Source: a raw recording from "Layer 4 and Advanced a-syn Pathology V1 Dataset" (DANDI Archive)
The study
Alpha-synuclein preformed fibrils (PFFs), which seed Lewy-like aggregates, were injected into mouse primary visual cortex (V1), and neuronal calcium was imaged there in living mice, in layer 4 at 3-6 months after injection and in another mouse line at a later stage.

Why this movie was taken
It is one of many recordings, a spontaneous activity run in Scnn1a-Cre:GCaMP8s mouse 1159, 3 months after injection. The file does not say whether this mouse got fibrils or was a control. Two-photon imaging shows GCaMP8s, targeted mainly to layer 4 excitatory neurons; it brightens when they fire and does not label aggregates. Left: fluorescence at one fixed contrast. Right: same field, rise above each pixel's 30th percentile in this clip, black 0% to white +95%; fine speckle is noise and embossed edges are tissue motion. The clip is an excerpt (raw frames 1264-1863 of 3000, 10 per s), four averaged per frame, so 150 frames about 0.4 s apart, 0 to 59.6 s; brief events are blurred. Frames were rigidly aligned (largest shift 2 px) and smoothed; bleaching was not corrected. Scale not recorded; the view may be rotated or mirrored. No stimulus is stated. The clip was not chosen for its content and may be uneventful.

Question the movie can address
Which cells, if any, change in brightness during the minute, when, for how long, and are any changes isolated or shared across the field?

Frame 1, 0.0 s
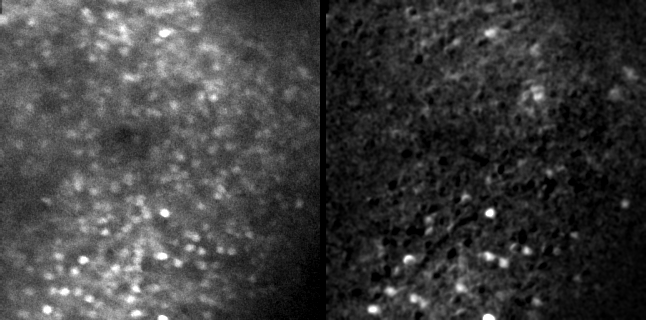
Excitatory neurons of primary visual cortex, mostly in layer 4, fill this field. In V1 generally, these cells receive visual input from the thalamus, excite one another and relay activity toward the upper layers, while local inhibition helps keep firing sparse. When one fires, calcium enters through voltage-gated channels and binds GCaMP8s, so its soma brightens and then fades as calcium is pumped out. Without a stated stimulus, this run probes the circuit's ongoing activity. The wider study asks whether seeded alpha-synuclein aggregates alter it, but this mouse's treatment is unknown and aggregates are unlabelled.

Somatic activity now looks sparse. Of the many visible somata, perhaps a dozen stand clearly above their own low level, several of them close together where labelled cells are densest. Among the strongest is a compact, isolated soma, which has probably just fired a burst or is firing still. A softer patch farther away may be a few slightly out-of-focus cells or active neuropil. Most other neurons sit near baseline. A weaker diffuse rise, about 17% in the neuropil (axons and dendrites) between somata, spans the field, so shared input may be active. Silent somata rise only about half as much and edges look embossed, so tissue movement also contributes. Cells that are bright in raw fluorescence but not in the relative view may simply hold more indicator or steady calcium. One frame cannot show whether the active cells fired together.

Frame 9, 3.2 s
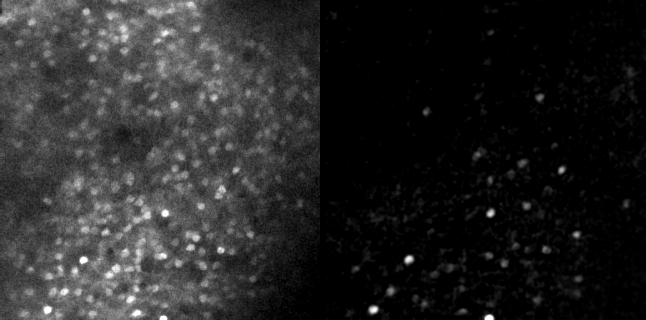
Layer 4 neurons are firing in a staggered sequence rather than in one synchronous burst. One soma at the edge of the dense lower group brightens by 0.4 s, another farther up by 1.2 s, an isolated cell beside the dark, cell-poor patch by about 2 s, and two more near the middle of the field at 2.4 s. The first stays near the display ceiling until about 2.0 s, probably by repeated spiking. The others fade over a second or two, as expected when firing slows and calcium is cleared. The strongest soma and a few others stay bright throughout, so they probably keep firing, though most are weaker by 3.2 s.

The diffuse rise peaks near 1.2 s, wanes, and drops sharply between 2.8 and 3.2 s. Shared activity in neuropil has probably ended. Silent somata lag well behind the neuropil only in the first second, when movement softens them. Later they fall with it, so a focus shift is a poor explanation for the drop. The soft upper patch resolves into at least two neighbouring neurons, which then fade.

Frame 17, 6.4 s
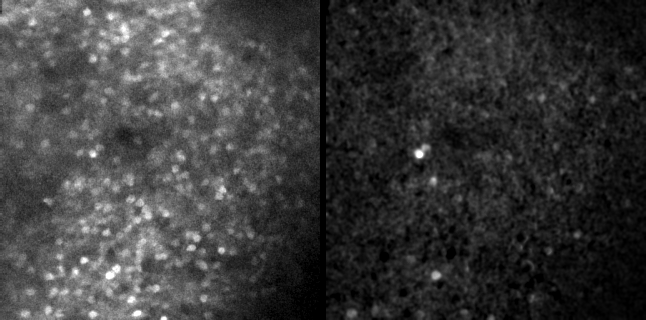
Most of the neurons that were firing earlier have fallen quiet, and by 6.0 s almost all are near baseline. The bright somata in the dense lower group dim steadily over about three seconds. That is slow for GCaMP8s after a brief burst, so their firing probably tapered off rather than stopping at once.

Between 6.0 and 6.4 s a different, small set comes on. A neuron beside the cell-poor patch jumps from near baseline to the strongest rise in the field, with a weaker adjoining neighbour, another soma just below and one in the dense group. The jump within one frame fits a burst of spikes.

A diffuse rise returns across the field in the same step, the neuropil going from slightly below baseline to about 15% above it. Shared input to axons and dendrites, perhaps with arousal, could explain it. Dark spots reappear at several somata, but silent somata do not dim in this step. They brighten less, in proportion, than the neuropil around them, as expected for silent cells overlaid by neuropil light, so a focus shift is not needed.

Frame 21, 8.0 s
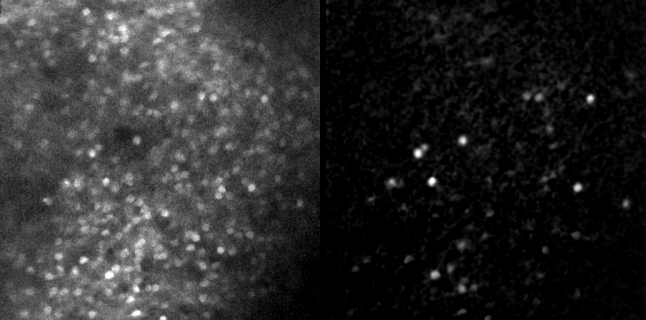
Layer 4 recruits a scattered set of neurons over about a second, so this is a loosely shared episode, not an isolated burst. At 6.8 s the soma below the first responder brightens strongly, and another lights up far across the field. By 7.2 s a neuron at the rim of the cell-poor patch, one near the far upper edge of the labelled area and a small group on the opposite side have joined. Most neurons between them stay near baseline. The spread follows no clear wavefront, which fits sparse recruitment by common input, though 0.4 s sampling cannot show the finer order.

The diffuse rise peaks near 6.8 s, with embossed edges marking tissue movement, and is gone by 8.0 s. The main somata outlast it, so focus shift alone cannot explain them. Several stay bright for a second or more, probably through repeated spiking, while the first responder begins to fade. An arousal or body-movement episode could link tissue motion, neuropil and firing, but behaviour is not shown.

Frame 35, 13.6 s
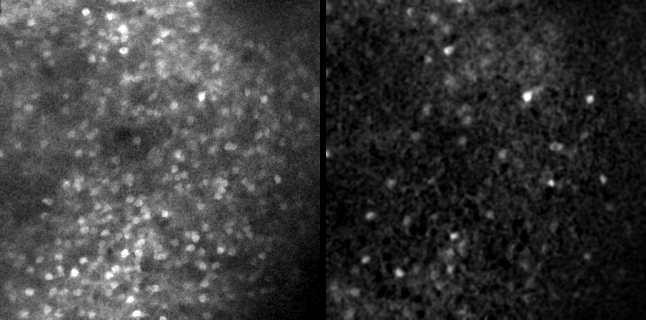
Layer 4 activity passes from one sparse set of neurons to another, with partial overlap. The set recruited around 7 s has dimmed together by 8.8 s, and the first responder and the soma below it are faint by 10.0 s, so their firing has probably ended. By then a neuron near the upper end of the field, one far across from the cell-poor patch and several by the dense group have come on. The rim neuron stays raised through both episodes. The upper-end neuron fades over two to three seconds, suggesting tapering firing, whereas the far neuron rises again to near its peak at 12.0 s, which fits a second burst. A soma in the lower group stays raised from about 10 to 13 s.

At 13.6 s one of a pair that was only weakly active at 8.0 s brightens sharply, consistent with a strong burst; the short streak beside it could be a dendrite or its neighbour. The upper-edge neuron and the upper-end neuron also brighten again, so some cells rejoin successive episodes. A diffuse rise returns too. Most silent somata still rise with it, only less than the neuropil, so their dark spots fit silent cells within active neuropil rather than loss of focus.

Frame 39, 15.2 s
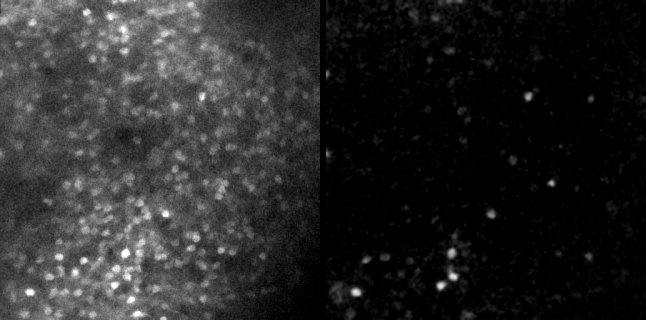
Layer 4 activity now shifts toward the dense lower group, where several neurons join within less than a second. By 14.4 s, one soma at the group's outer margin and two close together within it have brightened. All three strengthen by 14.8 s, when a soma on the group's upper edge also stands out and another just above the close pair, weakly raised since about 12 s, reaches its peak. Shared local input or mutual excitation could recruit such near neighbours, but proximity alone does not show that they are connected.

The strong responder from 13.6 s stays bright through 14.4 s, then fades, so its burst probably lasted about a second. The streak beside it fades with it, which favours its own dendrite over an independently firing neighbour without proving it.

The diffuse rise collapses between 14.8 and 15.2 s, while the lower somata remain bright. Their signal is therefore mostly their own firing, not neuropil or a focus shift.

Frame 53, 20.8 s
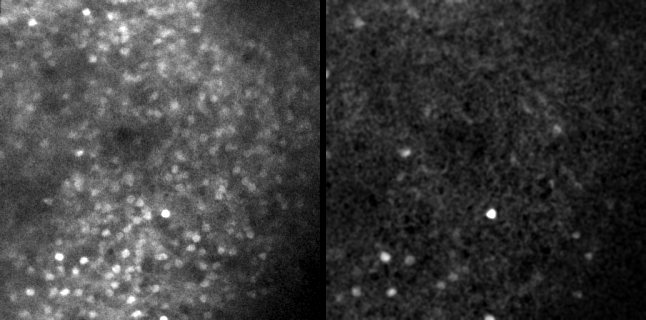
One neuron at the upper edge of the dense lower group switches to prolonged firing while its neighbours take turns. It nearly falls quiet at 16.0 s, rises sharply by 17.2 s and stays at or near the display ceiling through 20.8 s. GCaMP8s decays too fast for one brief burst to explain this, so it probably keeps spiking. With treatment unknown, nothing links this to aggregates.

Within the group, the close pair dims at 16.0 s, recovers by 17.2 s, then fades after about 19 s, as does the outer-margin soma. Another neuron peaks near 18.8 s, and two more are prominent by 20.0 s, so activity passes among cells even within this small area. A neuron beside the cell-poor patch comes on by 18.8 s and stays raised.

The diffuse rise is present at 17.2, 18.8 and 20.8 s but nearly absent at 18.0 and 20.0 s. Silent somata rise with it, proportionally less than the neuropil, so repeated neuropil activity explains it better than loss of focus. The sustained neuron stays high through the gaps.

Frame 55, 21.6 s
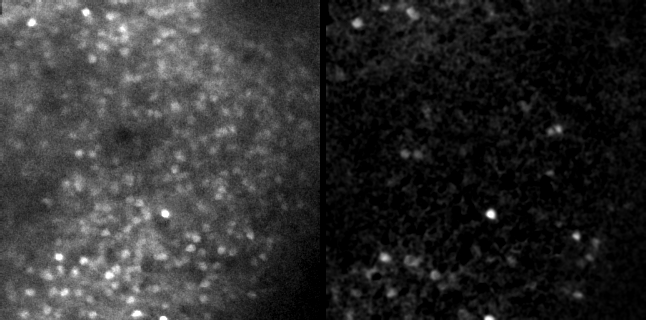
Layer 4 activity broadens again as scattered neurons come on beyond the dense lower group. At 21.2 s a soma at that group's far margin jumps well above its baseline, which fits a short burst, and it is already weaker by 21.6 s. One soma near the upper end of the field peaks in the same step and another keeps strengthening to 21.6 s. One inside the lower group rises from 21.2 s, while two of its earlier active members fade. The prolonged firer stays near the display ceiling.

Two neighbouring pairs emerge. Beside the cell-poor patch, the active neuron dims as the soma next to it rises to match it; across the field, a second soma appears beside one already raised. Shared input could recruit such neighbours, but movement has a real effect here: the raw image softens, and nearly all silent somata dim between 20.8 and 21.6 s, about half of them to below their usual level. The weaker rises are therefore uncertain, and some active cells may look dimmer than they are.

The diffuse rise falls away even as these dark spots deepen, which separates loss of focus from neuropil activity.

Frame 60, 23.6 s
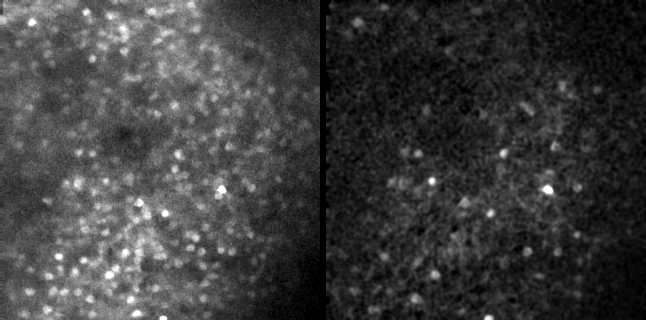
Firing moves from the dense lower group to neurons nearer the middle of the field. The prolonged firer dims from about 22 s after roughly five seconds near the ceiling. It is still raised at 23.6 s, so its firing has probably slowed rather than stopped.

Two widely separated neurons become strong together by 22.8 s: one below the cell-poor patch, already clearly raised at 22.4 s, and one far across from it, then only faint. A third, between them, first rises at 22.4 s, dips, and strengthens by 23.6 s. The two strong cells remain bright at 23.6 s, longer than one brief spike should last. Thin processes beside the far soma brighten with it at 22.8 s. They are probably its dendrites, where back-propagating spikes can admit calcium. Shared input could explain the near-joint onset, but 0.4 s sampling cannot show exact synchrony.

A lower-group neuron peaks around 22.4-22.8 s and fades. The diffuse rise strengthens at 22.8 s, dips, then returns; the two strong somata persist through the dip, supporting their own firing. As it returns at 23.6 s, many scattered somata begin to rise weakly.

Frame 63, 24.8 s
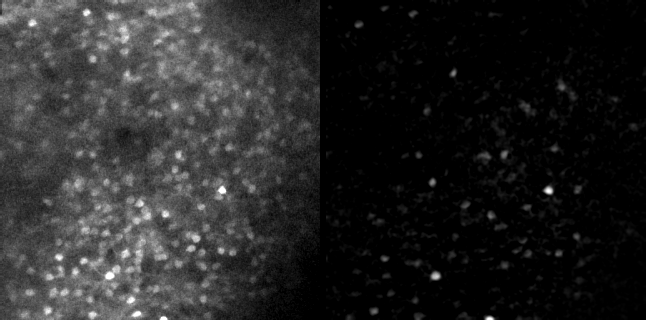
Layer 4 recruits its most tightly grouped set of neurons so far and then quietens. Around two dozen scattered somata that began rising at 23.6 s reach a brief peak together at 24.0 s, among them one below the strong far soma, two at the far margin of the dense lower group, and one above the cell-poor patch. Most weaken by 24.4 s and are faint by 24.8 s. A rise and fall this quick fits a few spikes each, unlike the sustained responders, and the shared timing suggests common input, although most neurons still do not join.

The far soma stays strongest through most of this, about two seconds after its onset, so it probably keeps spiking. Its partner below the cell-poor patch fades steadily, so their joint onset did not lead to equal durations. The neuron between them peaks around 24.0-24.4 s, then drops, while one in the lower group dips at 24.0 s and recovers.

The diffuse rise collapses between 24.4 and 24.8 s. Several remaining somata look flattened as the tissue shifts, so the end of neuropil activity and movement may both exaggerate their last dimming. The far soma and the lower-group neuron survive it, so their signals are mainly their own.

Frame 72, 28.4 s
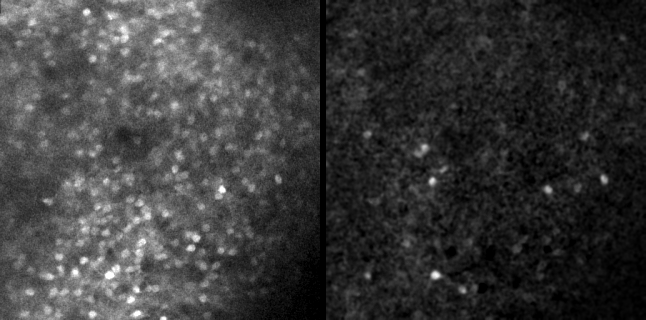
Layer 4 passes through a quiet spell and then recruits a new scattered set of neurons. The lower-group neuron weakens by 25.6 s. The far soma stays strong until about 26.0 s, more than three seconds after its onset, then declines slowly. At 27.2 s it is still clearly raised while almost every other cell is near baseline, so its repeated spiking has probably slowed rather than stopped.

Activity resumes by 28.0 s, when the lower-group neuron, the soma below the cell-poor patch and a close pair beside that patch brighten. All strengthen at 28.4 s, joined by a neuron near the far margin of the labelled area and a few weaker ones. The far soma recovers only slightly at 27.6 s and is fading again by 28.4 s, so it and its earlier partner below the patch are again unequally engaged.

The diffuse rise returns with this recruitment, reaching about 14% in the neuropil. Shared input, perhaps with arousal, could drive both neuropil and somata. Dark spots mark silent somata that rise less than their surroundings; they do not lose brightness, so a focus shift is unlikely. The strongest somata stand far above the diffuse rise, favouring their own firing.

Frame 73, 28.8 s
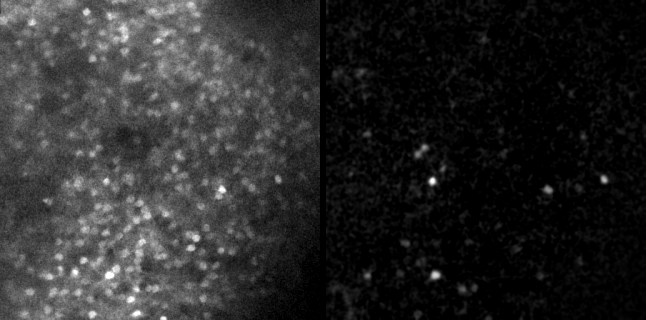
Layer 4 narrows from the broader recruitment at 28.4 s to a few neurons that are probably still firing. The soma below the cell-poor patch strengthens further, nearly to the display ceiling, while the field around it darkens. That fits additional spikes and cannot be explained by a shared rise. The lower-group neuron stays strong, and the close pair beside the patch dims modestly but now separates into two distinct somata, so both cells probably contribute. On the far side, the far-margin neuron holds its level while the far soma weakens.

The weaker participants, including isolated somata on either side of the patch, fade within this one step. The diffuse rise collapses and the lower group's dark spots vanish at the same moment. The tissue does not shift, and silent somata dim along with the neuropil instead of brightening as a return of focus would make them, so reduced neuropil activity probably accounts for much of that fading. A small elongated signal near the strengthening soma weakens instead of following it, which gives no support to its being that cell's dendrite.

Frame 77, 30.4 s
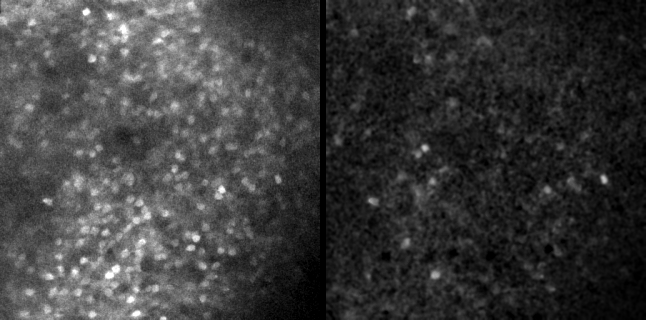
Layer 4 quietens for about a second before a new shared rise begins. The soma below the cell-poor patch fades steadily from near the display ceiling at 28.8 s to faint by 30.0 s, and the lower-group neuron dims too. Their firing has probably slowed or stopped while calcium is cleared. The close pair separates in time: one member strengthens at 29.2 s as the other weakens, so they do not share every burst.

A neuron above the patch brightens only around 29.2 s, which fits a few spikes. An isolated soma beside the lower group comes on at 29.6 s, dims, then recovers at 30.4 s.

At 30.4 s the diffuse rise returns within one step, to about 15% in the neuropil. Dark spots appear in the lower group, yet silent somata brighten rather than dim, so renewed neuropil activity is the likelier source and loss of focus is not. The far-margin neuron and one of the close pair rise well above it, favouring renewed firing, whereas the lower-group neuron gains less. The shared rise therefore does not lift all neurons equally.

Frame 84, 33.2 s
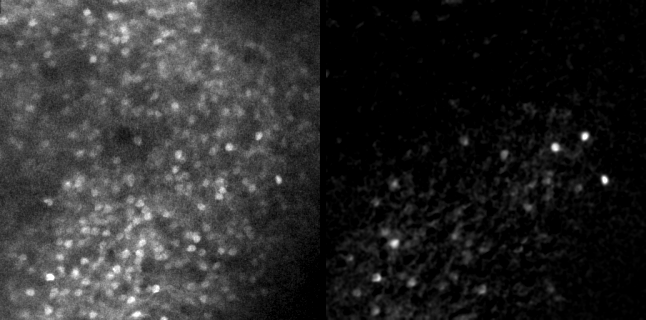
Layer 4 firing moves from cells around the cell-poor patch to a small cluster near the far margin of the labelled area. One member of the close pair strengthens through 31.2 s, when a neuron above the patch also peaks; both then fade, and the pair member is near baseline by 33.2 s. Its partner, the first responder at 6.4 s, stays weak, so the two again fire unequally but with their roles reversed.

The far-margin neuron instead climbs and stays near the display ceiling through 33.2 s, probably by repeated spiking. A nearby soma is modestly raised at 31.2 s and joins it strongly by 32.4 s, and a third rises from 32.8 s and is strong at 33.2 s. Shared local input or mutual excitation could recruit them in sequence. Two somata on the dense lower group's outer side also jump at 33.2 s.

The diffuse signal collapses at 33.2 s mainly in the upper half, while the lower part keeps an embossed texture. Tissue movement probably contributes and could exaggerate the weaker lower rises, but the three far-margin responders are too strong and compact for that.

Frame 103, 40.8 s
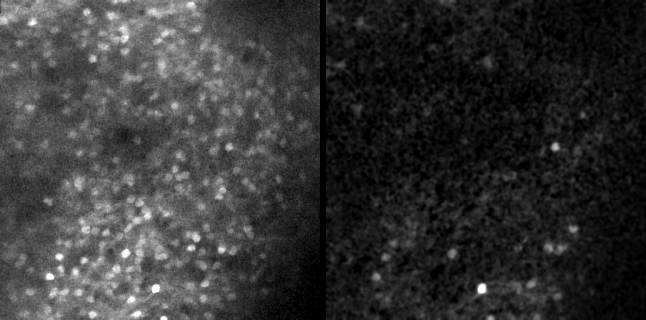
Layer 4 firing shifts from the far-margin cluster to scattered neurons in and beside the dense lower group. Two of the cluster's three responders weaken by 34.4 s, while the third fades more slowly. A different soma nearby is bright from 34.8 s and almost quiet by 38.4 s, so neighbours again take turns.

One of the outer-side somata that jumped at 33.2 s stays raised and reaches the display ceiling at 37.2 s, which fits a stronger burst within continued firing. A neuron within the lower group is faint at 36.8 s, strong at 38.4 s, still bright at 39.6 s and weaker by 40.8 s, which suggests a few seconds of repeated spiking. Several lower-field neurons overlap with it. They stand out while the diffuse signal is nearly absent, so neuropil cannot explain them.

Between 40.0 and 40.4 s another lower soma jumps to near the display ceiling and stays there at 40.8 s, probably with a strong burst. A thin process beside it brightens too and may be its dendrite. One far-margin responder also reactivates as the diffuse rise returns, so shared input is possible, yet most neurons do not join.

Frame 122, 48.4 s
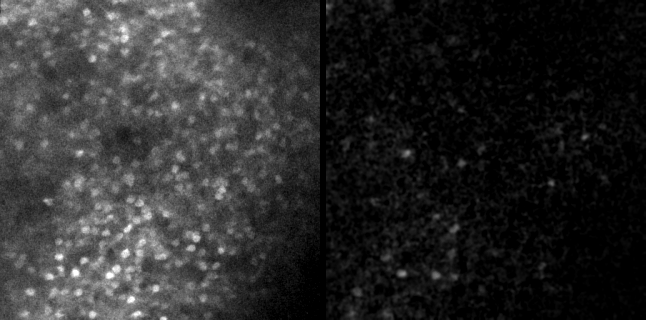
Layer 4 enters its longest quiet stretch so far, interrupted by one brief, shared rise. The diffuse signal is gone by 42.0 s, and the far-margin responder fades with little left by 43.2 s. The strong lower soma declines more gradually, remaining visible at 46.0 s and still faintly raised at 47.2 s. That is too slow for calcium clearance after a single burst, so it probably kept spiking at a falling rate. Of two adjacent neurons on the lower group's outer side, one outlasts the other.

At 44.0 s the diffuse rise returns for a single step and a few lower somata come on with it, two of them adjacent. One of these peaks at 44.4 s, shows a thin process beside it at 44.8 s, then fades by 45.6 s; a spot along that process is raised again at 47.2 and 48.4 s while the soma stays weak, so it may belong to another cell. Almost nothing is active from about 45.6 to 46.8 s. The adjacent neuron then returns by 47.2 s and persists, and by 48.4 s a neuron beside the cell-poor patch and another lower soma join. Resting neuropil brightness stays steady across the minute so far, so bleaching does not explain the lull; weaker common input could.

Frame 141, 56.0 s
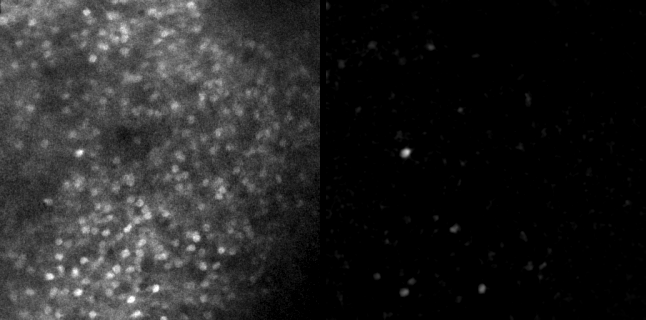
Layer 4 ends its lull with another scattered recruitment, then narrows to a few firing cells. The lower somata active at 48.4 s are quiet by 49.6 s. At 50.8 s a different lower soma reaches the display ceiling as the diffuse rise strengthens, joined by two neurons on the far side and one beside the cell-poor patch. The patch neuron is weak by 52.0 s, fitting a brief burst, whereas the far pair fades more gradually. The lower soma strengthens again around 52.4 s and is still faintly raised at 56.0 s, so it probably kept spiking at a falling, uneven rate.

The diffuse rise returns at 54.8 s, then nearly vanishes by 56.0 s. Its dark spots are again silent somata rising less than the neuropil around them. The lower soma that burst near 40.8 s brightens with it, but peaks at 55.2 s after the diffuse signal has gone, so it is firing again. Another soma beside the patch, only intermittently raised before, becomes the strongest by 56.0 s, so its signal is its own firing, not neuropil or shared input lifting everything.

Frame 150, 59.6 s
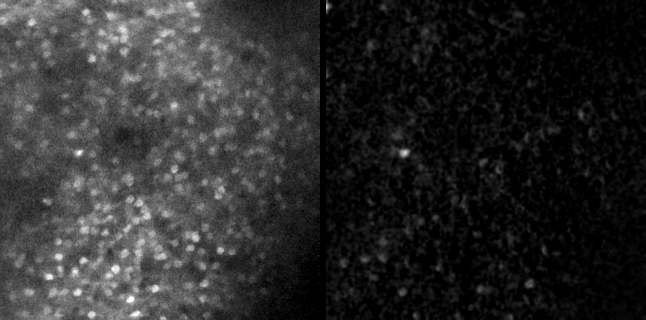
Layer 4 ends the minute with one neuron still firing and little strong activity elsewhere. The soma beside the cell-poor patch stays raised for the whole interval: it dims to a low at 58.0-58.4 s, jumps by 58.8 s, peaks at 59.2 s and is clearly weaker at 59.6 s. GCaMP8s would have decayed after a single burst, so the cell probably kept spiking at a lower rate and then fired again. It weakens while the diffuse rise grows at 57.2-57.6 s, which again separates its firing from neuropil signal.

A few scattered neurons, including one on each side of the patch, brighten modestly at 57.2 s and mostly fade by 58.4 s, fitting a few spikes from weak shared input. The lower somata dwindle, while another nearby is slightly raised from 58.4 s. Ring-like edges at 59.6 s mark a tissue shift, which contributes to the faintest late signals.

Across the minute, small, changing sets of neurons fired, with loosely shared episodes but no field-wide somatic burst. At most about a tenth of the measured somata were clearly raised at once. Without a known treatment, this pattern cannot be attributed to alpha-synuclein.

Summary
Layer 4 excitatory neurons in V1 combine thalamic and local input, while inhibition generally keeps their firing sparse. When they spike, calcium enters and GCaMP8s brightens, then fades as calcium is cleared. Here, small, changing sets of neurons fired against a mostly quiet population: about 150 of 361 measured somata rose by more than 30% at least once, but never more than about a tenth together. About a dozen somata were active at 0.0 s and more by 1.6 s, but most were quiet by 6.0 s. Scattered recruitments followed around 6.4-8 s, 10 s and 13.6 s. Activity then centred on the dense lower group (14.4-21 s), where one neuron stayed near the display ceiling for about five seconds. Two distant neurons became strong together at 22.8 s, but one outlasted the other, and about two dozen somata peaked briefly at 24.0 s. After a lull near 27 s, firing resumed around the cell-poor patch, then reached a far-margin cluster by 33.2 s and lower somata around 37-41 s. The longest quiet stretch, about 42-50 s, was broken by a brief shared rise at 44.0 s and ended with another scattered recruitment at 50.8 s. One neuron beside the patch remained active at 59.6 s.

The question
The movie answers this largely. It clearly shows individual neurons changing: some rises lasted about a second or less (23.6-24.8 s), others two to more than five seconds (17.2-22.4 s, and the far soma from 22.8 s to beyond 28 s). Some changes were isolated, such as the patch neuron at 56.0-59.6 s. Others were loosely shared among distant neurons (6.8-7.2, 13.6, 23.6-24.0, 28.4, 37.2 and 50.8 s), but never by most somata. Onsets cluster in time more than independent firing would: up to 16 somata began in one 0.4 s step, whereas time-shuffled traces rarely exceed nine. Neighbours were only slightly better correlated than distant cells. A diffuse rise of 10-20% was widely shared, yet strong somata persisted without it (15.2, 24.8 and 33.2 s). It is probably mostly neuropil: silent somata rise with it, proportionally less than their surroundings, instead of dimming. Movement or focus change clearly matters only at a few moments, mainly 0-0.8, 7.2 and 21.2-22.4 s. Weak rises, spike counts, exact synchrony and any effect of fibrils remain uncertain.

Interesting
1. Some neurons stayed bright for seconds while their neighbours changed. This could reflect persistent depolarization, sustained input or weak local inhibition. In another fibril model, layer 2/3 neurons of somatosensory cortex became overactive and inhibitory neurons were fewer (PMC8643497), but treatment here is unknown. I am fairly confident of the durations, but not of the cause. Faster imaging with targeted electrophysiology could resolve the spiking, and manipulating interneurons could test inhibition.

2. Three far-margin neurons were bright together at 33.2 s, and all three were modestly raised at 13.6 s. Outside the 30-36 s episode their traces still correlate (mean r about 0.36, against about 0.1 or less for typical pairs). They may form a recurring ensemble with shared input or mutual connections. Confidence is moderate to low: the trio was picked after seeing the movie, and one member fired largely without the others at 24.0 and 40.8 s. The full recording could be tested the same way, and optogenetic stimulation of one cell could test connections.

3. The diffuse rise recurred, often with scattered recruitment. In layer 2/3 of V1, neuropil activity is coherent over at least 200 micrometres and varies with brain state (PMC5519560), so an arousal-linked input could drive both neuropil and somata here. I am confident that it recurs and that focus change is not its main cause. However, it can vanish within 0.4 s, faster than the somata fade, so some of it may be a brightness change unrelated to calcium. Tracking pupil and running, with a calcium-insensitive reference fluorophore, could separate these.

